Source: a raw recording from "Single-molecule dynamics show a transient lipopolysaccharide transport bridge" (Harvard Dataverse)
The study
The authors image bacteria (inferred to be live Escherichia coli) with one dye-labelled subunit, LptA, B, C, D or E, of the machine that carries LPS from the inner to the outer membrane. Some sets vary LptC or LptA-fusion expression, or inhibit LpxC.

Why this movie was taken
It is one of a series with arabinose-inducible LptC(G153R), a mutant with disrupted LptA binding, at doses labelled 0, 1, 5, 15 and 30; this is dose 1 (concentration unknown). '43min' in the file name is unexplained. Yellow to white is labelled LptC (tag and dye unknown), an inner-membrane-anchored subunit, seen by TIRF only on the coverslip side. Blue is one inverted phase-contrast still from about 26 s earlier, repeated in every frame. No stimulus is recorded. The 150 frames, 0.10 s apart (0 to 15.2 s), begin a 51 s recording. The crop is 30.7 µm wide, 0.080 µm per pixel, smoothed, background-subtracted, with fixed contrast and no bleach or drift correction. Spots can bleach, blink or leave the lit zone; some may be dye on the glass. Brightness and spot counts are not comparable between movies.

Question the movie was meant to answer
How do individual labelled LptC molecules behave when LptC(G153R) is induced at this dose?

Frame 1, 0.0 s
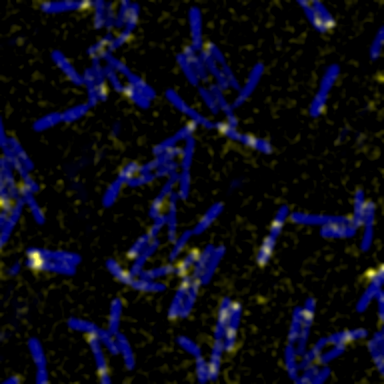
These are rod-shaped *E. coli*, single and in small clumps, whose outer surface depends on LPS made at the inner membrane. From other work, LptB2FG uses ATP to extract LPS and pass it through LptC, whose single helix anchors it in the inner membrane, to LptA. LptA links end to end across the periplasm to LptD/LptE, which insert LPS into the outer membrane. A complete bridge should hold LptC nearly still, whereas LptC without that link should wander in the membrane. The G153R mutant binds LptA poorly and could compete for places on LptB2FG, leaving transporters unbridged. Whether the dye marks this mutant or normal LptC is not stated, so the test is whether labelled molecules stay put or roam at this low dose.

At the start, labelled LptC is sparse and uneven: the isolated rod right of centre carries several separate spots along its length and at one end, while many neighbours show little signal above background. One end of a cell pair at the left holds a much brighter patch, probably several molecules together. Fainter haze within cells could be fast-moving LptC blurred during exposure, or background. A few spots lie off the cells, probably dye on glass. One frame cannot separate bridged from mobile molecules; persistence will.

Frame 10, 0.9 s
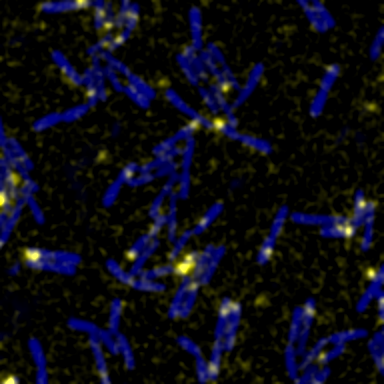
Labelled LptC already shows two behaviours within a second: in a few places it persists, but along most cells its pattern rearranges. The end of the left-hand cell pair stays bright throughout, as expected if LptC is held there by a bridge, though a patch of several molecules could persist while its members exchange. The isolated rod right of centre instead goes from several spots to mainly one near its lower end, and the spot at the pole of the top-right cell lasts to about 0.6 s, then fades. These losses could be LptC diffusing out of the lit membrane, bleaching or blinking.

In the central clump, signal brightens from 0.6 s and remains, and a compact spot appears at a cell junction by 0.8 s. Probably several molecules overlap there, or roaming ones slow down. In the short rod at upper right, signal shifts from one end to the other, about 3 µm. That is fast for a membrane protein, so these are probably different molecules. Much longer dwell times are needed to identify bridges.

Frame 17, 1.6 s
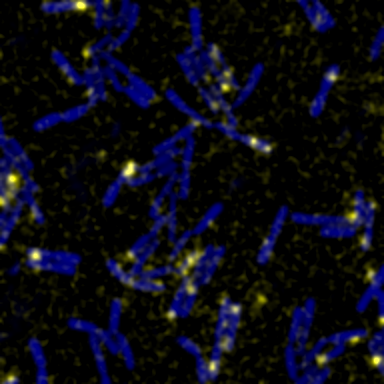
Some labelled LptC now appears to switch between roaming and pausing. In the rod angling down and right from the central junction, signal is smeared at 1.0 to 1.1 s, then sharpens by 1.2 s into a spot that stays within a few tenths of a micrometre until 1.6 s. That would fit a wandering LptC being captured, perhaps through LptB2FG and an LptA bridge, though random slowing or a second molecule could look the same. Another spot, about 1.3 µm farther toward the pole, appears at 1.6 s.

The junction spot holds its place to 1.2 s, dims, and is gone by 1.6 s, so any anchoring there ended or its dye bleached. In the central clump, the bright patch breaks into an elongated group of weaker spots, favouring several independent molecules over one stable complex. Signal meanwhile gathers at a cell end left of centre. The left-hand pair's end stays lit, still the best candidate for long-held LptC.

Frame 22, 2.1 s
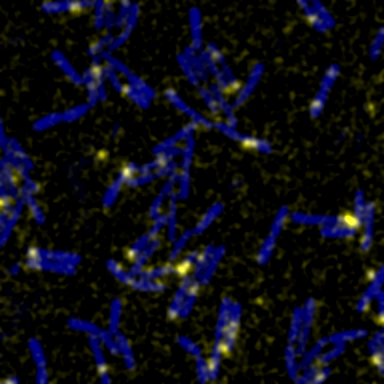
Labelled LptC mostly makes brief stops here, a few tenths of a second, rather than lasting stays. In the horizontal rod at right, a spot appears mid-cell at 1.7 s, holds within about 0.3 µm, dims at 2.0 s and is gone at 2.1 s. In the curved rod at lower right, another brightens at 1.7 s, holds to 1.9 s, then vanishes in one frame. Such abrupt loss would suit one dye bleaching or blinking, but a freed LptC moving away could look the same, so these stays don't measure bridge lifetime.

The horizontal rod's far end brightens sharply at 2.0 s while its mid-cell spot, some 2.6 µm away, is still visible; additional LptC probably gathered there rather than that molecule jumping.

In the rod below the central junction, the suspected capture at 1.6 s did not last: signal smears, then sharpens about 0.8 µm nearer the junction by 1.9 s, making transient slowing or exchange likelier than a stable bridge. The left-hand pair's end dims but stays lit, still compatible with anchoring.

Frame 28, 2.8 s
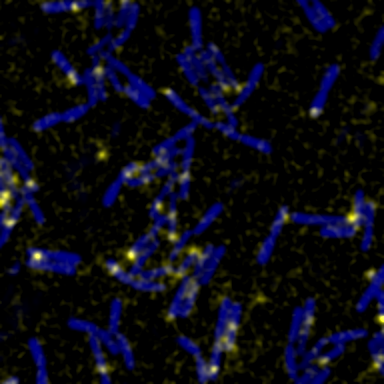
Labelled LptC now shows a spread of dwell times, from frame-to-frame flicker to stays of most of a second. In the central clump, the cell-end spot at lower left keeps its place throughout and brightens from 2.4 s, as captured LptC might. A brighter patch about 4 µm away peaks at 2.2 s, splits by 2.4 s and largely disperses by 2.8 s, so it was probably several molecules crossing or pausing together. The cell-junction cluster left of centre also spreads along adjacent cells after 2.4 s.

In the rod below the central junction, the spot seen at 1.9 s stays within a few tenths of a micrometre until about 2.6 s, then disappears. Calling this transient slowing was premature: brief anchoring fits too, with bleaching possibly ending the record. The left-hand pair's end dims, then rebrightens about 0.4 µm away, weakening the case for one fixed complex. An off-cell spot, probably dye on glass, also flickers while stationary, so dimming alone cannot signal release.

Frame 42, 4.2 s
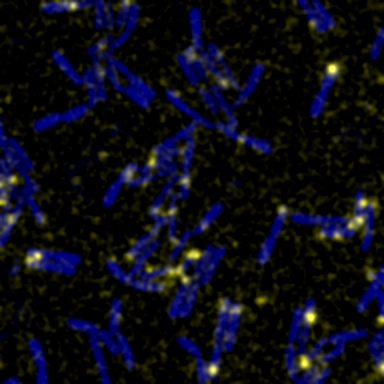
Some labelled LptC now stays put for one to nearly three seconds, the longest compact stays so far and better candidates for bridge-held molecules. In the central clump, the lower-left cell-end spot, in place since about 1.4 s, lasts to 4.0 s, then drops to a faint remnant by 4.2 s; it elongates briefly at 3.0 to 3.3 s, so it may hold more than one molecule. The neighbouring curved cell's end keeps its spot until 3.7 s and loses it by 4.0 s, while the meeting point of the lower V-shaped group stays lit within about 0.2 µm throughout. Release, bleaching or blinking could end such stays: an off-cell spot, probably dye on glass, goes dark from 3.3 s and faintly relights in place at 4.1 s.

Other LptC stays mobile or exchanges. In the short upper-right rod, signal passes from one pole to the other, where it holds from 3.5 s; both poles are lit at 3.0 s, favouring different molecules. The left-hand pair's end separates into two spots by 4.2 s, further evidence of several molecules there.

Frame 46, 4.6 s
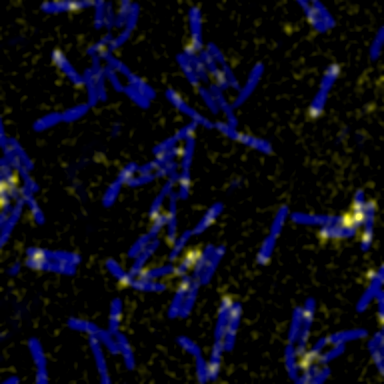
Labelled LptC keeps exchanging along these cells while a few sites retain signal. At the left-hand pair's end, the two spots at 4.2 s reduce to one by 4.4 s, which then holds its place. This fits loss of one molecule by bleaching or diffusion, leaving a neighbour that may be anchored. The site where cells meet in the central clump stays occupied, though its changing shape suggests several molecules.

In the right-hand clump, signal spreads along one short cell at 4.3 s, then brightens at the adjoining cell junction by 4.5 s. A spot on the upright cell drifts about 0.4 µm and is still there, dimmer, at 4.6 s, when a brighter one lies about 0.7 µm away; with both lit at once, they are different molecules rather than one that jumped. Another spot there stays within about 0.4 µm from 4.3 s.

The short upper-right rod has both poles lit at 4.6 s, again favouring different molecules. An off-cell spot, probably dye on glass, vanishes after 4.3 s, so sudden loss still cannot identify release.

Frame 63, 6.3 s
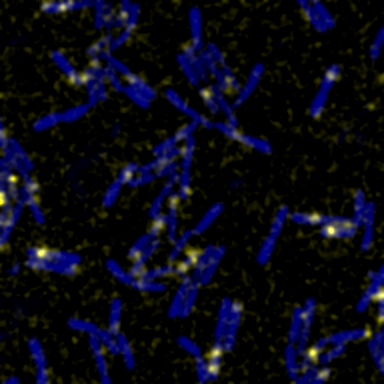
The clearest candidate yet for anchored LptC appears in the right-hand clump. A spot on the short lower cell comes up within two frames by 5.1 s, then keeps a steady brightness and stays within about 0.1 µm to 6.3 s. A one-helix test protein diffuses at about 0.4 µm²/s in this membrane [PMC4276291], so free LptC should wander the better part of a micrometre in a second. Linkage through LptA to the outer membrane is plausible, though confinement at a cell contact or dye stuck beneath the cell would also look still. At the adjoining junction, signal stays bright to 6.0 s, moves about 0.4 µm after 5.7 s, and is lost by 6.3 s; release or bleaching could explain that. On the upright cell, by contrast, a spot creeps about 1 µm in small steps to 5.9 s, as unbridged LptC might, alone or with LptB2FG.

In the curved lower-right rod, a mid-cell spot and one about 2.4 µm away at the pole are both lit at 5.3 to 5.4 s, so these are different molecules; the polar one then holds to 6.3 s. LptC at the isolated rod's lower pole brightens at 5.5 to 5.7 s, then disappears. The left-hand pair's end dims and rebrightens, again suggesting exchange or blinking.

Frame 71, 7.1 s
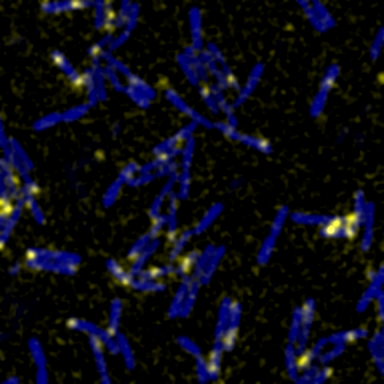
Labelled LptC keeps exchanging around one site that does not. In the right-hand clump, the spot on the short lower cell keeps its place and brightness, now for two seconds, while other spots gather beside it and by 7.1 s form a broad patch against it. It stays resolved from these neighbours, so it remains the best anchoring candidate. The neighbouring horizontal rod loses its spot after 6.5 s; bleaching or departure could explain this.

In the short upper-right rod, a spot that was near the upper pole at 5.9 s has moved in small steps about 1.3 µm toward mid-cell by 7.0 s and slowed there, the path expected of one LptC diffusing in the inner membrane. In the lower-right clump, a bright spot lasts to 6.7 s, when a second is already lit about 0.9 µm away; by 6.9 s only the second place is bright, so this is exchange rather than movement.

The left-hand pair's end spot moves poleward at 6.4 s, dims strongly by 6.6 s and brightens again by 7.1 s, favouring turnover or blinking over a fixed bridge. In the rod below the central junction, a near-pole spot appears by 6.8 s while another, about 2.8 µm away at the junction end, remains, so these are different molecules.

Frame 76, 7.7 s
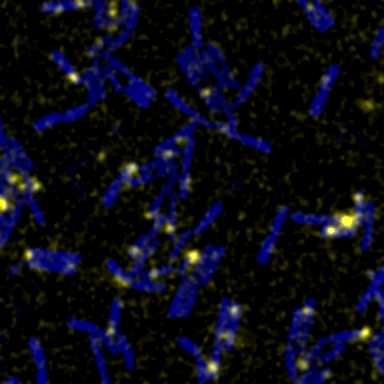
Labelled LptC shows both behaviours side by side: one molecule apparently drifts along its cell while another signal stays fixed. In the curved lower-right rod, a spot moves in small steps about 1.2 µm toward the pole by 7.7 s. Its continuous path suggests one unbridged LptC diffusing in the inner membrane, unlike the earlier 2.4 µm change there.

In the right-hand clump, the broad patch resolves into separate sites. The spot on the short lower cell stays within about 0.1 µm and keeps the brightness it has had since about 5.1 s, now 2.6 s, as a single anchored LptC would. Signal at the neighbouring junction rearranges, then concentrates into a bright spot, probably several molecules converging or overlapping.

Below the central junction, the near-pole spot fades after 7.1 s, while one nearly 3 µm away, already faintly lit beside it at 7.1 s, brightens at 7.3 s, so these are different molecules. The left-hand pair's end stays occupied. In the short upper-right rod, the spot that had moved in from the pole now holds beside mid-cell within about 0.3 µm.

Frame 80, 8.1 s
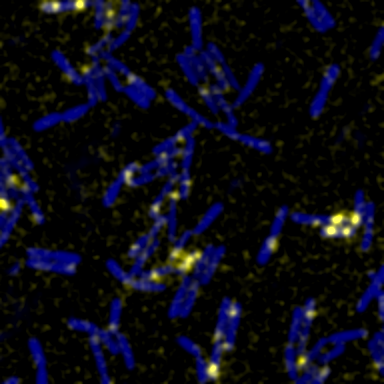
The dense patch in the right-hand clump was several labelled LptC molecules lying close together, not one large complex. The junction signal, merged at 7.7 s, opens out at 7.8 s, and from 7.9 s four spots sit about 1 to 1.5 µm apart and largely keep their places to 8.1 s. One is the long-held site on the short lower cell, which stays put while its neighbours rearrange. This strengthens it as an anchoring candidate, though exchange within the site remains possible. The other three could be newly captured or simply pausing.

The bright spot near the lower-centre cell contact similarly breaks into an elongated group. In the isolated rod, LptC signal appears at 7.8 s and stays within about 0.3 µm, dimming at 8.0 s and recovering.

The left-hand pair's end is dark from 7.9 s, as is the curved lower-right rod's pole. Bleaching, blinking or departure could explain either loss. The pair's end, my early favourite for long-held LptC, now looks more like a site of turnover.

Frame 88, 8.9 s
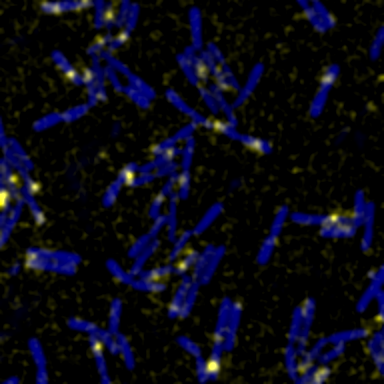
The strongest anchoring candidate has now ended. In the right-hand clump, the LptC signal on the short lower cell outlasts two of its neighbours, holds its place and brightness to 8.7 s, and is gone in the next frame. It stayed about 3.6 s at one brightness level and began and ended sharply, as a single labelled LptC would, long enough to suggest a link through LptA. Loss in one step with no visible drift fits bleaching or blinking as well as release.

Other stays are shorter. The isolated rod keeps its spot from 7.8 to 8.7 s, then is dark for a few frames, with weak signal near the same place by 8.9 s. In the rod below the central junction, haze near the pole sharpens by 8.6 to 8.8 s and smears again at 8.9 s, as briefly slowed LptC might. In the short upper-right rod, a spot appears near the upper pole at 8.2 s and moves in small steps about 1 µm inward by 8.9 s, repeating the path seen there around 6 to 7 s; it looks like one diffusing LptC, not a held one.

The left-hand pair's end relights by 8.8 s, after a spot 1.5 µm away at 8.4 to 8.5 s, supporting turnover or blinking there.

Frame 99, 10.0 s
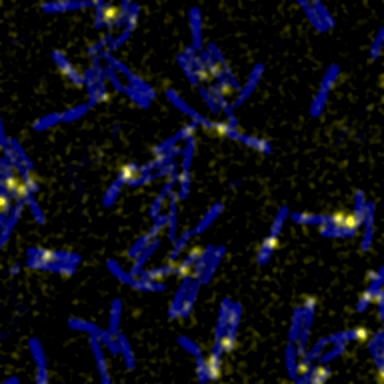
Labelled LptC returns to some places it had just left and settles at a few new ones, as roaming molecules might when captured or slowed, or as one dye blinking would. In the isolated rod, weak haze at 9.1 s gives way to a spot by 9.3 s that stays within about 0.2 µm to 10.0 s, at the place occupied from 7.8 to 8.7 s; a blinking anchored LptC or a site that recaptures LptC would both fit. The curved lower-right rod's pole relights at 9.4 s and holds nearly as still, and the spot near the pole of the rod below the central junction, there since 8.6 s, lasts to 9.9 s while shifting about 0.5 µm. Where cells meet left of centre, a bright spot stays within about 0.3 µm throughout.

In the right-hand clump, bright spots are present by 9.3 s on the short lower cell, about 0.4 µm from the earlier long stay, and at the junction. The first lasts to 9.9 s; the second dims at 9.8 s, then two spots occupy the junction, favouring exchange or blinking. In the horizontal rod, a weaker spot moves about 1 µm toward the free end by 10.0 s, as unbridged LptC would.

The short upper-right rod's spot slows beside mid-cell and is lost by 9.6 s. The left-hand pair's signal now lies more than 1 µm inward from its end, further evidence against lasting anchorage there.

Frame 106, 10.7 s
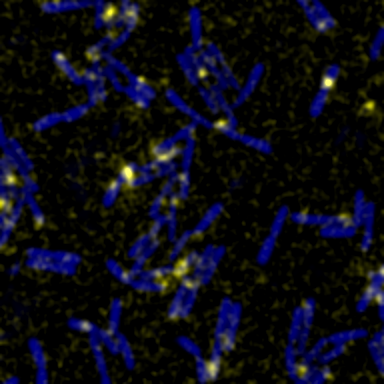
Some LptC stays end here while another begins. In the isolated rod, the spot held since 9.3 s shifts about 0.4 µm at 10.1 to 10.3 s, dims at 10.4 s, leaves a faint smear toward the lower pole at 10.5 s, and is gone by 10.6 s. That shift and smear hint at LptC released into the inner membrane, though the smear is close to background and bleaching remains possible. At the curved lower-right rod's pole, signal is brightest at 10.1 to 10.2 s, then dims while moving about 0.5 µm farther into the pole and is lost by 10.7 s, as one or more molecules leaving or bleaching would look.

In the short upper-right rod, a spot returns at 10.1 s beside mid-cell, where the last inward-moving one had stopped, brightens by 10.5 s and stays within about 0.3 µm, as slowed or newly captured LptC might. Where cells meet left of centre, a bright spot holds its place throughout, within about 0.2 µm, while in the central clump signal gathers at a cell contact by 10.5 s and spreads again, favouring mobile molecules there. The right-hand junction still alternates between one spot and two, then fades.

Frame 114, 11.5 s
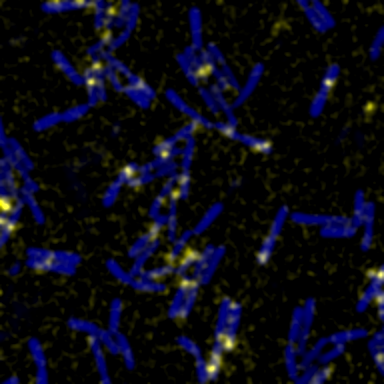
Labelled LptC gathers at rod poles in this interval. In the isolated rod, haze gives way to a spot about 1.4 µm from the lower pole at 11.1 s, the same place lit from 7.8 to 8.7 s and 9.3 to 10.0 s. It dims at 11.2 s, and by 11.3 s the pole is lit while weak signal remains farther in, so these are probably different molecules; the polar one lasts to 11.5 s.

In the rod below the central junction, the far pole brightens from 11.0 s and stays lit, while signal farther toward the junction appears by 11.5 s, so at least two molecules may be present.

Longer stays continue elsewhere. The short upper-right rod's spot holds within about 0.2 µm, now more than a second, though dimmer. Where cells meet left of centre, the bright spot also keeps its place, while the central clump's signal disperses and regathers, the clearest contrast here between held and mobile LptC, although overlapping cells at the contact could hide exchange. An off-cell spot, probably dye on glass, dims and recovers in place, so dimming alone does not mean release.

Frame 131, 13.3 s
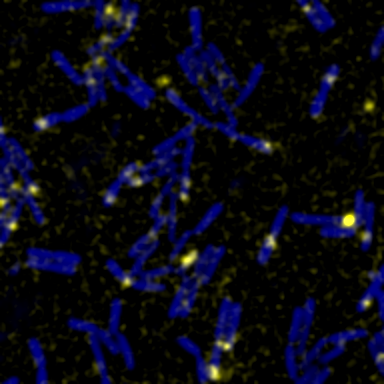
Labelled LptC keeps a few places for two to three seconds while exchanging elsewhere. In the short upper-right rod, the spot present since 10.1 s stays within about 0.5 µm to 13.3 s, though it blurs at times and steps about 0.3 µm near 12 s, making it one of the longer-lived candidates for a bridge. Its opposite pole also lights at 13.3 s, so at least two molecules are in that cell. The far pole of the rod below the central junction also stays lit, but dims at 12.6 s, so one anchored molecule or several pausing at the pole would fit.

In the isolated rod, the polar stay ends: both sites glow weakly at 12.1 s, then signal sharpens about 1.5 µm inward at 12.4 s, dims, and brightens there again by 13.0 s. This is once more the place that held LptC between 7.8 and 10.0 s and at 11.1 s, so either one anchored dye blinks there or the site recaptures LptC.

At the right-hand junction, signal returns by 11.8 s, fades at 12.6 s, then flares by 13.1 s and stays bright to 13.3 s, probably from overlapping molecules or an unusually bright dye. A new off-cell spot shows that sudden appearance need not mean capture.

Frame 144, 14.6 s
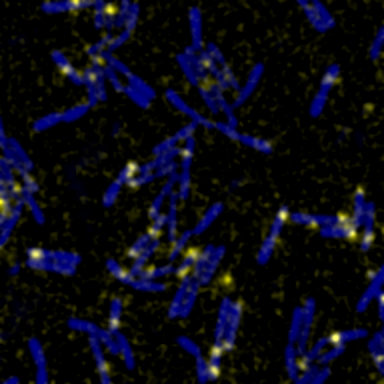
The right-hand junction's flare was probably several labelled LptC molecules overlapping, rather than one unusually bright dye as I allowed at 13.3 s: the compact signal holds to 13.7 s, elongates at 13.9 s, weakens into separate spots at 14.1 s, brightens again at 14.3 s, forms two bright spots at 14.4 s and disperses into weaker ones by 14.6 s. Such gathering and spreading suits mobile or briefly paused LptC.

In the isolated rod, the upper pole lights by 13.7 s while the spot nearer the other end, about 2.4 µm away, is still visible. They are therefore different molecules; the inner one fades by 14.6 s as the polar one stays.

The short upper-right rod keeps LptC near its long-held site, now about 4.5 s if unbroken, while the opposite pole goes dark by 14.2 s. That site is now among the better bridge candidates, though exchange remains possible. The left-hand pair's end lights at 13.9 s, nearly goes dark by 14.2 s and relights at 14.4 s, again favouring turnover or blinking. The central clump's lower-left cell end, dark until about 14.2 s, regains weak LptC by 14.4 s. A new off-cell spot, probably dye on glass, also holds still, so stillness alone cannot prove anchoring.

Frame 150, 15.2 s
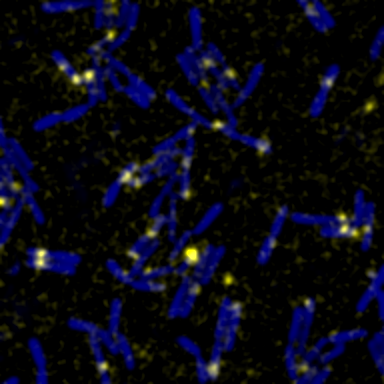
Labelled LptC ends this stretch as it began, with a few persistent sites among brief, exchanging ones. Where cells meet in the central clump, neighbouring signals give way to one compact, very bright spot by 14.8 s, which stays within about 0.2 µm to 15.2 s. Several molecules probably overlap there; the stillness fits capture, but 0.4 s is too short to show a bridge.

The left-hand pair's end dims at 14.8 s, then holds two spots about 0.6 µm apart across the paired cells from 15.0 s, possibly one in each, again favouring turnover. In the isolated rod, the inner spot that faded at 14.6 s brightens again at its old place by 14.8 s beside the polar one, and both then fade; blinking of a held molecule or recapture at that site would fit.

The short upper-right rod retains its site, now about 5.1 s if unbroken, though between 14.7 and 14.9 s its spot dims and moves up to about 0.6 µm before returning, leaving a brief release or exchange possible. Overall, LptC looks mixed, mobile and possibly bridged; linking that mix to G153R needs the other doses and bleaching controls.

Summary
*E. coli* must move LPS from the inner membrane to its outer surface. From other work, LptB2FG extracts it and passes it through LptC to LptA, which spans the periplasm to LptD/LptE. LptC in a complete bridge should stay nearly still; unlinked LptC should diffuse in the inner membrane. Here labelled LptC did both throughout, and total signal over the cells fell only about 15% in 15 s. Many stays lasted a second or less. The clearest long one, in the right-hand clump (5.1 to 8.7 s), held one brightness, stayed within 0.1 µm and ended in one frame, as a single held molecule would. The short upper-right rod kept a site from 10.1 to 15.2 s. Twice before (5.9 to 7.0 s, 8.2 to 9.2 s) a spot moved in from that rod's pole in small steps, about 1.3 µm, and stopped near there; with a 1.2 µm drift in the curved lower-right rod by 7.7 s, these are the best evidence of diffusion. Several apparent jumps were two molecules lit at once. Bright patches separated into several spots at 7.8 to 8.1 s and 13.9 to 14.6 s. The left-hand pair's end stayed lit to 5.4 s, then was repeatedly lost and relit, favouring turnover or blinking.

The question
Partly answered. At this dose labelled LptC looks mixed: some molecules stay within 0.1 to 0.6 µm for seconds, and others roam (5.9 to 7.7 s) or exchange places. A one-helix test protein diffuses at about 0.4 µm²/s in this membrane [PMC4276291], so second-long stillness needs some restraint. It fits bridging through LptA but does not prove it: off-cell spots, probably dye on glass, are equally still and also vanish or flicker, and LptC in a large LptB2FG complex could be slow without a bridge. Bleaching and blinking cut stays short, so bridge lifetime cannot be read. The same mix appears without arabinose: the share of tracks of at least 0.5 s that stayed compact was 14% here, 13 and 19% in two uninduced movies, 9% in another dose-1 movie, 11% at dose 5 and 16% at dose 30. With crowded spots and one or two movies per dose, this shows no clear effect but cannot exclude one. Which LptC is labelled is also unknown.

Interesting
In the isolated rod, LptC was repeatedly seen within about 0.3 µm of one place: 7.8 to 8.7, about 9.0 to 10.1, 11.1, 12.4 and 13.0 to 15.2 s, with gaps. The short upper-right rod does likewise. One anchored molecule whose dye blinks, or a transporter site that recaptures LptC, would fit. Confidence is high for the repeat, low for the cause. Two-colour imaging with LptB or LptD, using a low-blinking dye, would help.

Both those rods narrow at mid-cell, and almost no spots lie at the narrowing; no spot was seen to cross it. They may be dividing, so each half would be a separate field for diffusion. Confidence is low to moderate; a division marker would test it.

Two cell contacts, the lower V-shaped group's meeting point and one left of centre, are almost never dark over 15 s. Long-held LptC, overlapping cells or dye beneath them could explain this. Confidence is high for the persistence, low for the cause.

Some rods are nearly silent: the lower-left one shows a clear lasting spot only at 6.4 to 6.7 s, and another at upper left lights its end only after 12 s. If the label is on induced LptC, uneven switching-on, known for the arabinose system at low inducer [PMC3935871], could explain this; tilt, uneven labelling or chance could too. Confidence is low; a co-expressed arabinose reporter would test it.

